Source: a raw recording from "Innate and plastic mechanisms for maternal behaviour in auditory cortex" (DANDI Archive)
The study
The authors imaged calcium in excitatory or inhibitory neurons of the auditory cortex of female mice while playing pure tones, recorded pup distress calls, and calls morphed to be faster or slower. They ask how much of the cortex's sensitivity to pup calls is innate, and how experience with pups and oxytocin shape it.

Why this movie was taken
It is one of many recordings, made to measure sound responses in mice with different pup experience; it was not chosen for what it shows and may be uneventful. Mouse EV06 (C57BL/6) is a pup-experienced virgin female, co-housed with a mother and litter. Her left auditory cortex is imaged in vivo by two-photon microscopy. The single grey panel shows a calcium indicator (type not recorded) in excitatory neurons; a cell brightens as calcium rises with firing. Pure tones in half-octave steps were played, but sound times are not stored, so no change can be matched to a tone. Frames are 0.256 s apart; the clip runs 0 to 59.14 s (raw frames 742-975 of 1450). Each frame is a running mean of 3 (0.8 s), lightly smoothed, with fixed contrast (gamma 0.7). Motion and bleaching are uncorrected. Scale not recorded; the picture may be rotated or mirrored.

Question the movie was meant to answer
Do excitatory neurons in this field change in calcium during a period of tone presentation, and if so which ones, when and for how long?

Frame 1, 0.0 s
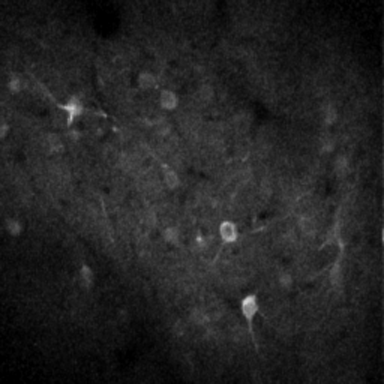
These excitatory neurons of the auditory cortex, in a mouse that has lived with a mother and her pups, take in sound-driven input from the thalamus and from neighbouring cortical cells. When a tone drives one to spike, voltage-gated calcium channels open and calcium binds the indicator. In other recordings, calcium transients rise quickly and fade over about a second as pumps clear the ion. Tuning and local inhibition usually let each tone recruit only some cells, and the experiment asks which ones respond here.

At the start, most of the network looks quiet: a few somata stand out, while many are faint discs barely above the diffuse signal, which probably comes from fine dendrites and axons. One bright neuron near the centre is a ring around a dim nucleus, as expected for an indicator kept in the cytoplasm. Another, below it, fills its soma and one tapering process, and a third, star-shaped cell shows several thick processes. These may be active, but strong indicator expression or raised resting calcium would look the same in one frame. In the close-up, the dim neurons give a baseline against which a transient could show. Dark gaps are probably blood vessels, which carry no indicator.

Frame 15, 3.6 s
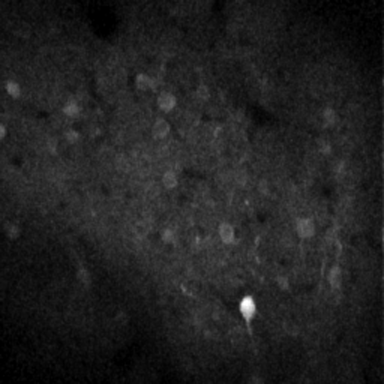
Neurons are firing in a staggered sequence, not as one group. The star-shaped and ring-shaped cells fade to near their neighbours' level by 3.6 s, so their early brightness was mostly elevated calcium from earlier firing, not strong expression alone. Meanwhile the tapering neuron brightens within about a second, along with its processes, and stays bright for over two seconds. That probably reflects a spike burst or repeated firing, but its soma reaches the display ceiling, which hides the true peak.

A previously faint neuron to its upper right joins by 1.3 s, lighting up its branching dendrites. These fade by 3.6 s while its soma stays visible, as expected if thin processes, with more membrane per volume, clear calcium faster. A slight focal shift could also remove fine branches, but many neighbouring somata hold steady, so it cannot easily explain these opposite changes. Whether tones drove this sequence cannot be told.

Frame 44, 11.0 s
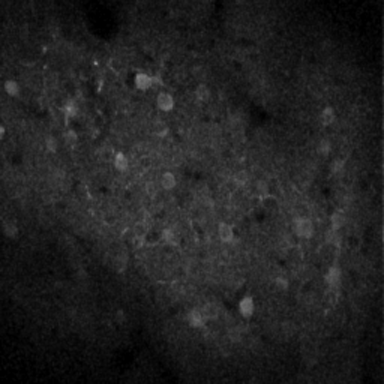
Firing is scattered, but several neurons now start within about a second of each other, without a population-wide burst. Near 5.5 s a neuron beside the tapering cell lights its soma and long processes, and a branched neuron at the field's edge fires with it; both peak near 6.4 s. The tapering cell interrupts its decline with a small second rise at 6.1 s. By 7.2 s a strong calcium rise fills the soma and dendrites of a previously dim neuron above the centre. The star-shaped cell from the start then fires again, brightest near 9.0 s, and a soma between it and the field centre flashes from 9.7 s, peaks near 10.5 s and is already fading at 11.0 s. Shared input could group the 6 s onsets, and such sparse recruitment would suit tuned cells answering different tones, but spontaneous firing would look similar.

The upper neuron's dendrites fade before its soma, supporting faster clearance in thin processes. The tapering neuron takes several seconds to dim, so residual firing or slow calcium and indicator kinetics prolong its signal. The fine segments scattered near 10.5-11.0 s may be active dendrites or axons, though a small focal shift could contribute.

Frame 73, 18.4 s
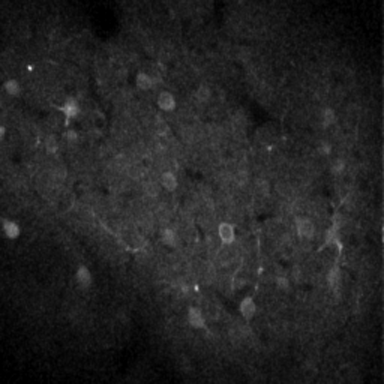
Some neurons now fire again after quieting, while new ones join, so activity is still staggered. The branched neuron near the field's edge, active around 6 s, refills its soma and dendrites with calcium from about 12 s, is brightest near 12.8 s, then fades. Within half a second of its onset, two neurons in the dim border region also rise: one at the field's margin and one teardrop-shaped. Both brighten a second time near 16 s, the margin cell more strongly, so repeated spiking prolongs their signal, helped by slow decay. The star-shaped neuron, which peaked near 9 s, fires again with them, rising from about 15.5 s, brightest near 16.6 s and declining by 18.4 s. Shared input could explain these joint onsets, though so could chance, and recurrence would suit cells driven by a returning preferred tone, but spontaneous bursts could do the same.

The soma active near 10.5 s is back at background by 13.6 s. At 18.4 s calcium rises in a ring-shaped neuron, the one seen at the start, while a beaded process brightens beside it, perhaps an axon with boutons or a varicose dendrite.

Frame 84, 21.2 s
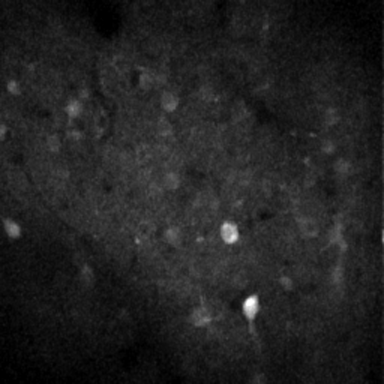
A small group of neurons starts firing together, and two of them carry the strongest bursts. The edge neuron, the neuron beside the tapering cell, the ring-shaped cell and the tapering cell all begin to rise near 18.4 s, with the margin neuron following by about 19 s. The ring cell fills its soma rim and several dendrites, reaches the display ceiling and peaks near 19.5 s; its dendrites fade sooner than its soma. The tapering neuron starts within the same frame or so, climbs more slowly, reaches its brightest around 20.0 s and is still high at 21.2 s, so it probably keeps spiking longer. The edge neuron peaks earliest among the bright cells, near 19.2 s, and falls within two seconds. Common input to a subset of cells would explain the joint start; their unequal durations would then reflect how long each one keeps firing. Whether a tone supplied that input cannot be told.

The beaded process seen at 18.4 s joins the tapering neuron's soma, so it is probably that cell's own dendrite rather than a passing axon.

By 21.2 s the ring cell's dim nucleus blurs, bright puncta vanish and new processes appear by a lower soma, as the tissue shifts; this probably exaggerates the late dimming.

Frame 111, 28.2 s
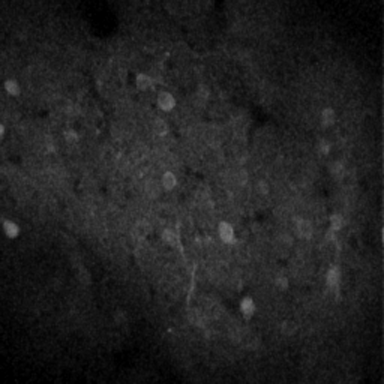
The network enters a quieter stretch in which calcium from the grouped bursts is cleared, though firing does not stop. The tapering neuron dims steadily from 21.2 s and is still above its neighbours at 28.2 s, its process fading ahead of its soma. That smooth decline suits pumps and slow indicator unbinding, perhaps with a few residual spikes. The ring-shaped neuron instead pauses: its rim brightens again near 23.3 s, with a thin dendrite showing, before it declines. A brief further burst could explain this, but its nucleus also sharpens as the tissue returns from its shift, so refocusing may contribute. The margin neuron rises over the same second and reaches its highest signal so far near 24 s, well above its level before the shift, so renewed firing is likely there; it then decays over several seconds.

The star-shaped neuron, still visible at 21.2 s, falls to background by about 25 s. Near the ring cell, different thin processes appear at 24.6 and 28.2 s without a clearly active parent soma. They are probably dendrites of cells above or below the plane, made visible by firing or a small focal change.

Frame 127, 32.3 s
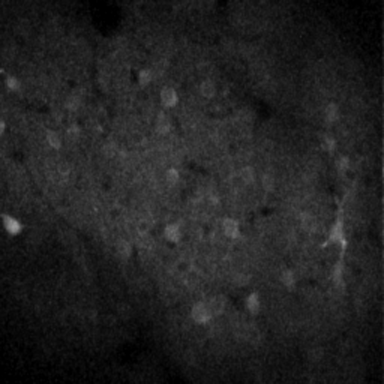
The quiet stretch ends as the edge neuron fires strongly. At 29.4 s it holds only faint signal, but by 30.2 s calcium fills its dendrites and soma. One basal dendrite is brightest first, while the soma rises in two steps to about 31.0-31.5 s, which suggests a second group of spikes. That order suits thin processes, whose high membrane-to-volume ratio loads calcium faster and, as in earlier cells, also clears it faster. Its place and branching match the neuron active near 6, 12 and 19 s, so this is the same cell firing repeatedly. Fine branches leading toward it between 30.2 and 31.5 s are probably its own dendrites.

The neuron beside the tapering cell starts within the same half-second and shows a short process that fades while its soma persists. The two cells also began together near 5.5 and 18.4 s, so shared input is more likely than chance, though the edge cell fired without this partner at 12 s. The margin neuron brightens from about 31 s. The tapering neuron continues to dim.

From 31.5 s the tissue moves by roughly a third of a soma width and stays displaced, and other somata change appearance, so movement probably exaggerates the edge neuron's fall by 32.3 s.

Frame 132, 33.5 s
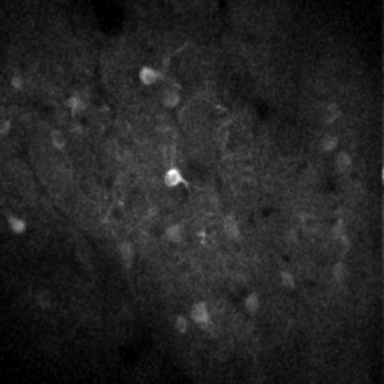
Several scattered neurons brighten within about a second of each other, soon after the tissue shifted. The neuron beside the tapering cell leads: its soma sharpens and brightens by 32.5 s, with a short process, peaks near 33.0 s and is fading by 33.5 s; refocusing probably adds to its gain. A ring-shaped neuron near the centre then climbs from about 33.0 s to near the display ceiling, its nucleus still dimmer than its cytoplasm, while thin processes light up alongside its soma. It is not the earlier ring cell, which lies closer to the tapering neuron and stays near baseline. The upper neuron rises with it and fills its dendrites; this is the same cell that burst at 7.2 s. The star-shaped neuron is just rising at 33.5 s.

The central soma was already in view and dim after the shift, at 32.3-32.8 s, so its surge is firing rather than a cell entering the plane. Shared sound-driven input, recurrent excitation or an arousal change accompanying the movement could group these onsets, but many somata do not join, so recruitment stays selective. The edge neuron keeps fading as calcium clears, with displacement adding to that fade and to the newly visible fine processes.

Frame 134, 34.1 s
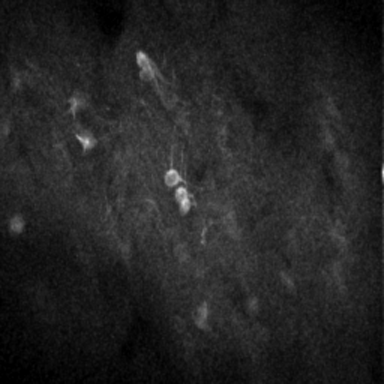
The cortex itself is moving here, so the apparent recruitment is mostly not new firing. The soma that appears just below the central ring-shaped neuron at 33.8 s repeats that cell's side process and thin ascending dendrites. At 34.1 s a further copy overlaps it, while other somata smear along a similar diagonal. Averaging three frames taken as the tissue jumped would superimpose the same neuron in several positions and dim each one, so the ring cell's fading need not mean calcium clearance. A neighbouring neuron firing there is possible but less likely.

The upper neuron's stretched second outline is probably also displacement, perhaps within a single scan. The bright star-shaped soma seen at 34.1 s is probably the small star-shaped neuron displaced. If so, its strong signal despite averaging suggests its calcium is still rising, as it was by 33.8 s.

A body movement by the mouse probably caused the shift; in other work movement also changes auditory cortical firing (PMC10499203), but this interval cannot separate that effect.

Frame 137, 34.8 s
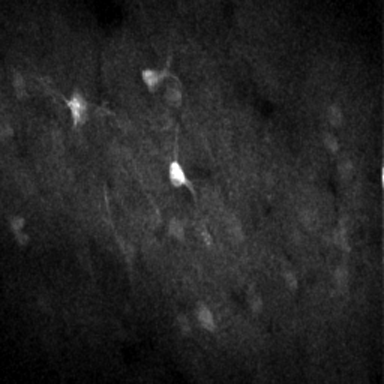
The jump ends, and the central ring-shaped, small star-shaped and upper neurons are still rich in calcium, so the burst outlasted the jump. Their duplicate somata drop out over about half a second, leaving one of each cell by 34.8 s. This supports displaced copies blended by averaging, rather than extra neurons firing briefly. The tissue does not return to its earlier place, however; it rests displaced by about a third of a soma width, so the plane through each cell probably differs from the one before 31.5 s.

The central neuron is again at the display ceiling with both processes visible, so its apparent fade was mostly blur. Repeated spiking or slow indicator decay could keep it bright. Its dim nucleus is now hard to see, probably because the focal plane cuts the soma differently or saturation hides the contrast.

The star-shaped neuron, only beginning to rise at 33.5 s, now has a bright soma and visible dendrites, consistent with continued firing, though part of its latest gain is the copies merging. The upper neuron's outline resolves into a moderately bright soma, with a process curving past a dim neighbour. Most other somata stay near baseline, so recruitment remains selective.

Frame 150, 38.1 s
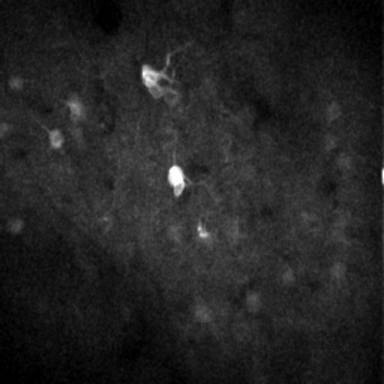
The earlier burst is winding down in some cells, but two neurons now add fresh signal. The small star-shaped neuron loses signal steadily from about 35 s and its processes shrink away, as expected when firing slows and pumps clear calcium. The central ring-shaped neuron stays near the display ceiling for over two seconds, so it probably keeps spiking, though saturation would hide a slow decline. The upper neuron dims gently to about 37.1 s, then its soma and branched dendrites brighten strongly by 38.1 s.

Just below the central cell, a short process with bright puncta strengthens by 37.1 s, before the next shift. It is probably an active dendrite or axon crossing the plane; its parent cannot be identified, and the tapering neuron's soma stays at baseline.

From 37.6 s the tissue jumps again: the central and upper somata both gain an overlapping outline. Averaging displaced copies should dim the upper soma rather than brighten it, so renewed firing is the likelier cause. A soma beside the star-shaped cell begins to brighten at 37.1-37.4 s, just before the jump, and shows a thin process without a clear duplicate, so it is probably newly firing.

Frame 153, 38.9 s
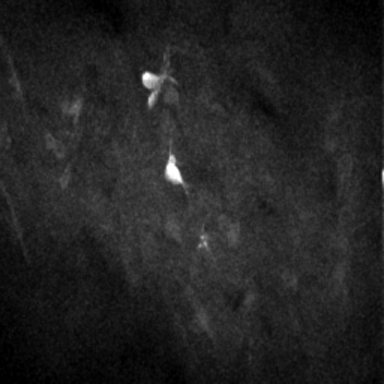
The upper neuron's renewed burst peaks as the cortex moves again, and it and the central ring-shaped neuron still hold high calcium. The upper soma is brightest near 38.4 s and remains bright despite blur, which supports renewed firing. The elongated body beneath it from 38.7 s is probably a distorted copy rather than a new cell. The central soma stays at the display ceiling while its outline changes from an overlapped oval to a tapered shape with a small cap, and its ascending process briefly doubles at 38.4 s. Continued spiking or slow indicator decay would both keep it bright.

Border somata stretch into diagonal streaks by 38.7 s, as expected if tissue moves during a scan. The soma beside the small star-shaped neuron splits into faint copies and dims, so blur probably causes much of its loss, though calcium clearance may add to it. The punctate process below the central cell also fades, through clearance, displacement or defocus.

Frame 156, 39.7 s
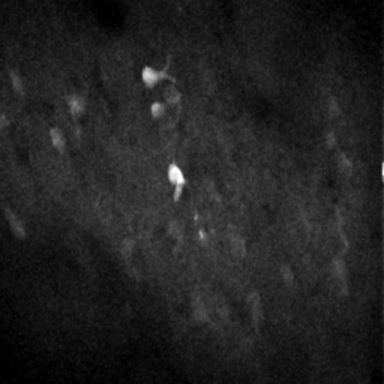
The central ring-shaped and upper neurons still hold high calcium from their long burst, while movement of the cortex explains most of the apparent rearrangement around them. The elongated body under the upper soma and the streaked border somata vanish together by 39.4 s, about as long as one displaced scan would persist in a three-frame average. A rounder body then appears below the upper soma as a stub appears below the central one. Both are probably copies from another jump; their unequal offsets suggest tissue moving during the scan. A separate neuron entering the plane remains possible for the round body.

The central soma stays near the display ceiling, so continued spiking or slow indicator decay remains likely. The upper soma is slightly dimmer by 39.7 s, perhaps from clearance, though averaging blurred copies would also lower it. The puncta below the central cell remain visible in changing positions, so displacement or defocus explains their earlier fading better than calcium clearance.

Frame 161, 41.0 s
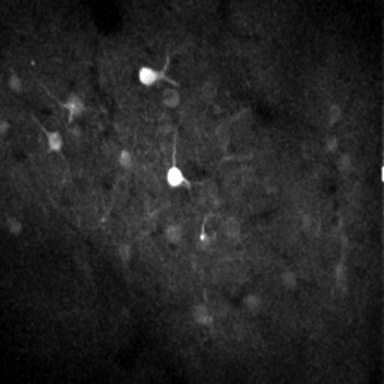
The cortex settles, and the central ring-shaped and upper neurons are still loaded with calcium about eight seconds after their rise began. The round body under the upper soma and the stub under the central one disappear together by 40.2 s, so both were almost certainly displaced copies, not a neuron entering the plane. The two somata then return to or near the display ceiling. Some of that gain is the copies merging, but such a long plateau still favours repeated spiking, possibly with slow indicator decay.

The central cell's ascending dendrite reappears at 40.7 s and strengthens by 41.0 s. The small star-shaped neuron and its neighbour brighten in their somata as well as their processes over the same half-second, and a soma between the star-shaped and central cells rises from background from about 40.5 s, near where one was active at 10.5 s. Dim somata nearby hold steady, so a short joint burst of firing is plausible. Fine branches also emerge elsewhere without bright parent somata, so returning focus probably explains part of this.

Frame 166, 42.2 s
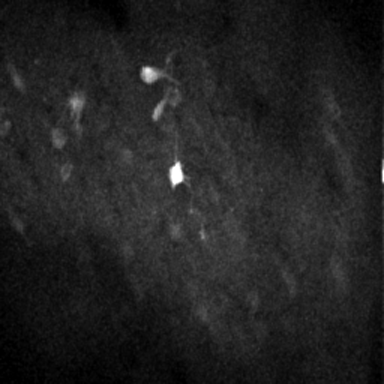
The central ring-shaped and upper neurons still hold high calcium, now about nine seconds after their rise began, while a weaker neighbour's signal has come and gone. The soma between the star-shaped and central cells is brightest near 41.2 s, then dims steadily to near background by 42.2 s. Most of that decline precedes the next jump, and several dim somata hold steady meanwhile, so a brief calcium transient is likely. However, fine branches nearby fade too, so a drift in focus could contribute.

The central cell's ascending dendrite weakens from 41.5 s while its soma stays saturated. Faster dendritic clearance as firing slows would explain this, as would defocus. The process and bright punctum below it also fade.

By 42.2 s the cortex is moving again: border somata streak, and an elongated body returns beneath the upper soma, closely repeating the 38.7 s pattern. That body and the faint soma below the star-shaped cell's neighbour are probably displaced copies, and the upper soma's late dimming is probably partly blur.

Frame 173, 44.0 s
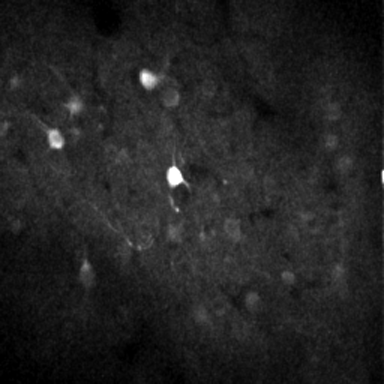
The small star-shaped neuron's neighbour now fires, while the central ring-shaped and upper neurons still hold high calcium about eleven seconds after their rise began. The elongated body under the upper soma and the faint soma below the neighbour are gone by 43.0 to 43.5 s as the cortex settles, confirming both as displaced copies. Only then does the neighbour climb, steeply from 43.5 to 44.0 s, as its process lights up. The star-shaped cell beside it holds or dims slightly, so refocusing alone is unlikely to explain the rise.

A teardrop-shaped neuron in the dim border region, the one that fired near 13 and 16 s, rises from about 43.0 s through 44.0 s. It was not visible at 41 s, when the tissue had settled in nearly the same place, so firing is likelier than a return to focus.

A curved, beaded process farther down also fills with signal from 43.8 s without a bright parent soma. It is probably an active axon or dendrite of a cell outside the plane. A short process with a bright tip appears directly under the central soma, apparently joined to it, so it is probably one of that cell's own neurites.

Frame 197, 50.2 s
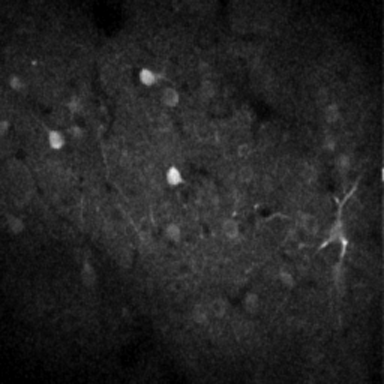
The long burst finally winds down, but only after the upper neuron fires again. By 45.1 s its soma returns to the display ceiling and its branched dendrites refill, while dim somata hold steady, so refocusing alone is an unlikely cause. Those dendrites fade by 47.1 s and the soma follows more slowly. The central neuron loses its ascending dendrite by 47.1 s but leaves the ceiling only by 49.2 to 50.2 s, so its firing has probably slowed or stopped. The star-shaped cell dims to near background. Its neighbour peaks near 44.5 s, dips by about 46.7 s, then recovers until about 48.6 s, so it may have fired again, though a focal change could add to the dip.

Near 46 s a small soma beside that neighbour brightens and is fading by 47.1 s, as fine processes appear across the field and the beaded neurite seen at 43.8 s lights up again, more strongly, in a V shape. A brief shared input could explain these, though a focal shift may contribute.

From about 49 s calcium floods the edge neuron's dendrites, and at 50.2 s two basal branches are brighter than its soma. Its position and branching show it is the same cell that fired near 30 s.

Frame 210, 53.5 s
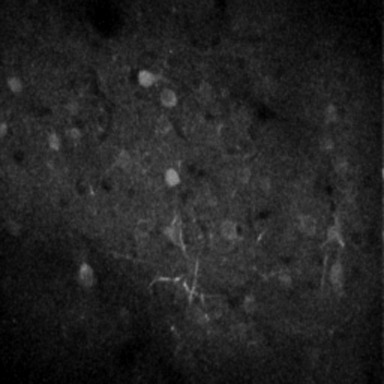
Activity passes from the old burst to a new group. The central and upper neurons, and the star-shaped cell's neighbour, dim together as calcium clears. The edge neuron's basal dendrites also fade from 50.7 s, and its soma never surges as it did after 30.2 s, so this burst was probably weaker, though the tissue is still displaced from where it lay then.

The soma between the star-shaped and central cells rises again at 50.7 to 51.5 s and fades by 53.5 s, its third clear appearance here. This supports recurrent brief firing, although fine processes emerging nearby suggest some refocusing.

From 53.0 s a dim soma below the central cell, beside the earlier ring cell, gains bright processes along it while the soma itself changes little, so they may belong to another neuron crossing the plane. The tapering neuron farther down stays at baseline. The teardrop-shaped border neuron brightens sharply by 53.5 s, and low in the field branching dendrites strengthen from 52.5 s without a clear parent soma. Shared input could group these onsets. The cortex is also drifting slowly back toward its earlier place, which can bring new fine processes into the plane, but the teardrop cell's abrupt rise favours firing.

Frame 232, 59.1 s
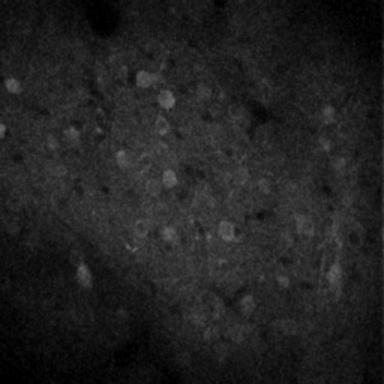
The network ends the clip with brief, scattered firing on a mostly quiet background. The soma between the star-shaped and central cells is faint at 55.3 s, surges by 56.3 s and has lost most of its signal by 57.3 s. Nearby somata barely change, so this fourth clear appearance is the best evidence that it fires in repeated short bursts. The teardrop neuron peaks around 54.3 s and decays over several seconds, confirming that its earlier rise was probably firing.

The branching dendrites low in the field and the processes beside the dim soma below the central cell fade by about 55 s; the tapering neuron stays at baseline. At 57.3 s the beaded, V-shaped neurite that lit up near 44 and 46 s does so again, still without a bright parent soma, then fades by 59.1 s. Its recurrence suggests an active process of a cell outside the plane; a thin process reappears with it, so the cortex's continuing drift back toward its earlier place may contribute. The central and upper neurons keep clearing calcium. Recurrence fits returning preferred tones, but without sound times spontaneous firing remains equally possible.

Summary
Excitatory neurons of the auditory cortex spike when excitatory input outweighs inhibition. Calcium then enters and brightens the indicator until pumps clear it. Here firing was sparse. Single cells lit their somata and dendrites, usually for seconds, while most neighbours stayed near baseline, but small groups often started within about a second. Star-shaped, ring-shaped and tapering neurons opened the clip. Groups of cells rose near 5.5, 12 and 15.5 s, and near 18.4 s the edge, ring and tapering cells and two others rose together.

After a quieter stretch, in which a neuron at the field's margin peaked near 24 s, the edge neuron and one beside the tapering cell fired from 29.5 s. The tissue shifted from 31.5 s, and from 33 s a central neuron, the upper neuron and the star-shaped cell rose. The central and upper neurons held high calcium until about 49 s, through repeated tissue jumps. The long-burst central neuron is not the ring cell, which lies closer to the tapering neuron; the upper neuron is the one that had burst at 7.2 s. The edge and teardrop neurons fired near 50 and 54 s, and by 59.1 s the network was mostly quiet.

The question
Partly. Some excitatory neurons clearly change calcium during this period. The central neuron is at baseline until 33 s, saturated for much of 34.8 to 48 s and near baseline again at 59.1 s, about 17 s above half of its displayed maximum. The upper neuron bursts briefly at 7.2 s, then stays elevated from 33 s, with renewed rises near 38, 41 and 45 s. The edge neuron fires repeatedly, peaking near 6, 13, 19, 31 and 50 s, and the teardrop neuron near 14, 16, 44 and 54 s. The ring and tapering cells burst near 19-20 s, and the margin neuron several times between 13 and 32 s, each lasting seconds. A soma between the star-shaped and central cells flashes near 10.5, 41, 51 and 56.5 s. Movement makes some onsets and durations uncertain, especially from 31.5 to about 50 s. Without sound times, the movie cannot show tone responses, tuning or effects of pup experience.

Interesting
1. The central and upper neurons stay calcium-rich far longer than their neighbours. Repeated firing is the likeliest cause for the upper neuron, because its isolated burst at 7.2 s decayed within seconds and its plateau shows fresh rises. In another recording of the same field, with pup calls, both cells also recover from bright episodes, which argues against permanently impaired calcium handling. Prolonged bursts in sparse auditory cortex neurons are known in mice trained on a sound (PMC7459331). Saturation hides the central cell's details. Cell-attached recording during imaging would settle it.

2. The plateau may depend on arousal or movement. The tissue shifted about a second before the central and upper neurons rose, stayed displaced through the plateau and drifted back as they faded. In the pup-call recording, a similar displacement again accompanied high signal in the upper neuron near 23-28 s and in both cells from 53 s. Confidence is moderate for the association and low for cause: the upper neuron also fires without movement, and a changed focal plane may contribute, although the central soma was still dim just after the shift. Tones themselves can trigger whisking and body twitches in mice (PMC13326863). Filming the face and body, with a calcium-insensitive marker, would test this.

3. Small groups start together: the edge neuron and the one beside the tapering cell near 5.5, 18.4 and 29.5 s, and the ring and tapering cells within about a frame of each other at 18.4 s. This suggests shared input rather than one cell driving another. Confidence is low, because the edge cell also fires without its partner and, in the pup-call recording, the ring and tapering cells' signals are nearly uncorrelated. Repeating identified tones while imaging would test it.

